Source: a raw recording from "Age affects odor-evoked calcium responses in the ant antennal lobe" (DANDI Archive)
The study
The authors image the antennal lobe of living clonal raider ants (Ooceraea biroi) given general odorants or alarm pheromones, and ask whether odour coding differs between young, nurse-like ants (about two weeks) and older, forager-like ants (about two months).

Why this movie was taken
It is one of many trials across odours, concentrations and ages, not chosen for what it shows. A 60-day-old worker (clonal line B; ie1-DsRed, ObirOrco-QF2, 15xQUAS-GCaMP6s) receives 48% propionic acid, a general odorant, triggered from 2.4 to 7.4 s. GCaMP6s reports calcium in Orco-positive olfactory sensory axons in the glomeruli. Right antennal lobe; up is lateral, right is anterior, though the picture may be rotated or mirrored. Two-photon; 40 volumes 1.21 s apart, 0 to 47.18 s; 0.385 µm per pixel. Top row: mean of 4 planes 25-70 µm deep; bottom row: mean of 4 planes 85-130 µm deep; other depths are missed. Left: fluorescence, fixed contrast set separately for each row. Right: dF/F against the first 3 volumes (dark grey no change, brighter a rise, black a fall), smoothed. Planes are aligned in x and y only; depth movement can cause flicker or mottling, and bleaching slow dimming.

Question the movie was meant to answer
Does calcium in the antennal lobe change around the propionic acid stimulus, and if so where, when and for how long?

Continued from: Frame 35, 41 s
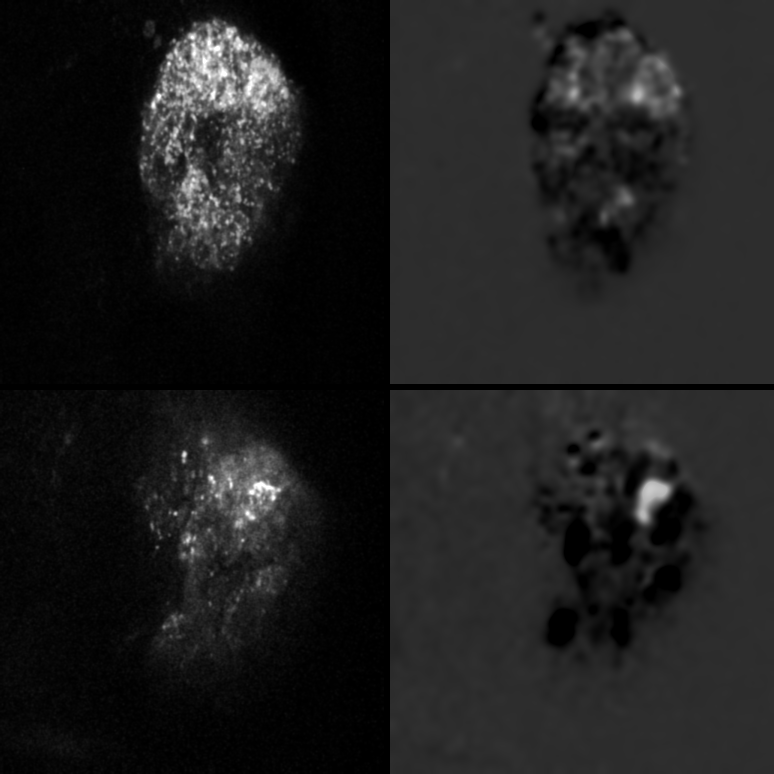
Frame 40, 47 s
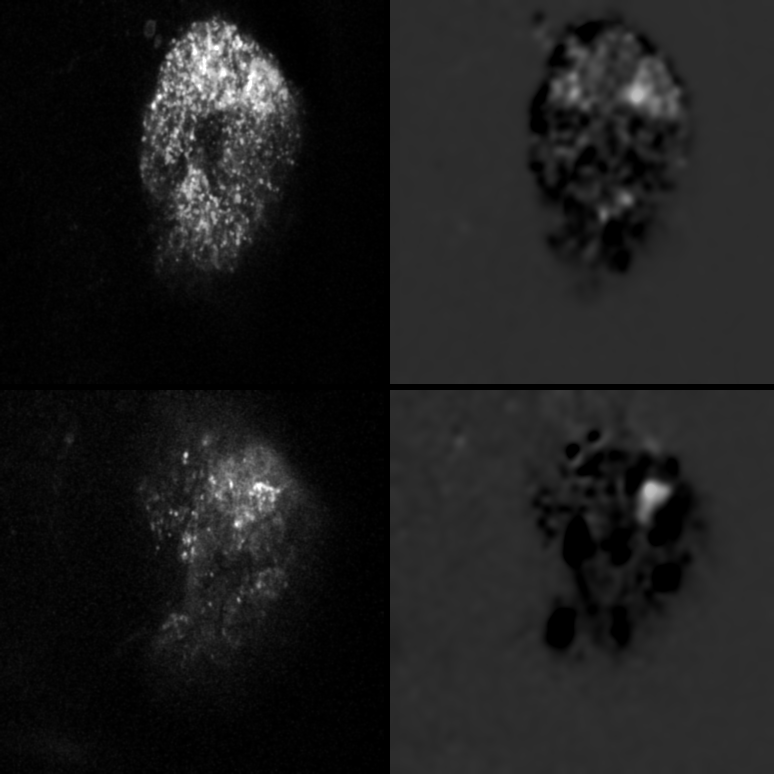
The Orco-positive axons of the deep anterior-lateral glomerulus still hold raised calcium when the recording ends at 47 s, almost 40 s after the trigger ended, but they have partly recovered. At 42-45 s the lobe returns close to its 19-21 s position, yet dF/F is about 100%, against about 150% then. General dimming of the deep planes explains only part of this difference. The sharper drop at 46 s comes with another depth shift and the return of shallow mottling, so that step is mostly a different cut. Full recovery is never seen.

The shallow anterior-lateral rise forms a rounded ring at 42-45 s, a glomerulus cut through its terminal-rich rim. Here it was dark at 19-21 s in a similar view, and it is now about 40% brighter than then while the rest of the shallow lobe has hardly changed. Its axons have therefore probably gained calcium late; one trial cannot show whether propionic acid drove this. Weaker rises nearby remain ambiguous.

The deep lateral puncta swing from a fall to a small rise by 44-45 s and back at 46 s, so their falls mostly reflect movement. The compact deep falls, including the posterior-medial one, persist and are deeper than at 19-21 s in a similar view, so displacement alone is unlikely; bleaching and reduced calcium remain unresolved.

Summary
Olfactory sensory axons carry odour signals from the antenna into the glomeruli, and GCaMP6s reports calcium in the Orco-positive axons before output neurons process it. The lobe was quiet at 0 s. After the trigger began at 2.4 s, axons in one deep anterior-lateral glomerulus loaded with calcium: ambiguously at 4 s, clearly by 5-6 s, and to about 150% above baseline by 10 s. Such confinement fits axons sharing a receptor sensitive to propionic acid. They held that level to about 21 s and fell to about 100% by 42-45 s in a similar view, so recovery was partial. Lingering acid, continued firing or slow clearance could sustain them.

A rounded shallow anterior-lateral glomerulus behaved differently. It dimmed by almost a fifth by 13 s, began to reverse near 19 s, and stood about a third above its starting level from 29 s onward.

The lobe also moved repeatedly in depth, notably near 4, 13, 19, 22-25 and 27 s and again from 39 s. These shifts changed how the planes cut the active glomerulus, turning its ring of terminals into a crescent, and filled the lobe with mixed rises and falls. Compact deep falls developed and persisted.

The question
Largely, yes. Calcium clearly rises after the stimulus starts in one deep anterior-lateral glomerulus: it is absent at 0 s, convincing by 5-6 s, strong at 10-21 s, and still present but lower at 47 s. Raw GCaMP6s brightens at the same site and the rise survives several depth shifts, so movement alone cannot explain it. A dimmer flank rose briefly at 5-7 s and faded, perhaps a neighbour. A second, shallow anterior-lateral glomerulus rises slowly from about 19 s; matched views support a real change, but its link to the odour is unproven. Exact onset is uncertain because a shift at 4 s hides early changes, and the end lies beyond the recording. The same ant showed neither rise with 4-methyl-3-heptanone, which argues against a response to the valve or airflow. Another old ant showed no comparable strong, sustained rise with propionic acid in its imaged planes. Single trials without a solvent control cannot prove that propionic acid was the cause.

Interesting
1. The deep axons keep raised calcium for almost 40 s after the trigger while declining by roughly a third. Persistence is well supported and partial decline moderately so; the cause is not known. In flies, intense odour pulses prolong sensory firing, while presynaptic GABA receptors sharpen the terminal response (PMC4994068). Odour measurement with a photoionisation detector, antennal recordings and rapid clean-air flushing would separate lingering acid from continued firing or slow terminal clearance.

2. The shallow anterior-lateral glomerulus falls, then rises more than 10 s after the trigger ended. The early fall also occurred in this ant's 4-methyl-3-heptanone trial, where it only deepened, so the late reversal is the distinctive part. Delayed odour drive, release from inhibition or spontaneous activity could cause it; confidence is moderate for the change and low for its cause. Repeated odour and solvent trials with motion correction in three dimensions would test it.

3. Compact deep falls, including the posterior-medial one, deepen by 47 s even in similar views. The posterior-medial fall also appeared with 4-methyl-3-heptanone, so inhibition specific to propionic acid is unlikely there; bleaching or slowly falling baseline calcium fits better. Co-expressing a calcium-insensitive fluorophore and blocking GABA receptors would separate these.

4. Even 48% acid strongly activates only one Orco-positive glomerulus during and soon after the stimulus in these planes. Receptor tuning may be narrow, or acid sensing may rely largely on Orco-independent receptors. Confidence is moderate for the sparse pattern and low for its cause. Full-depth imaging over a concentration series, Orco mutants and pan-neuronal GCaMP would test it.

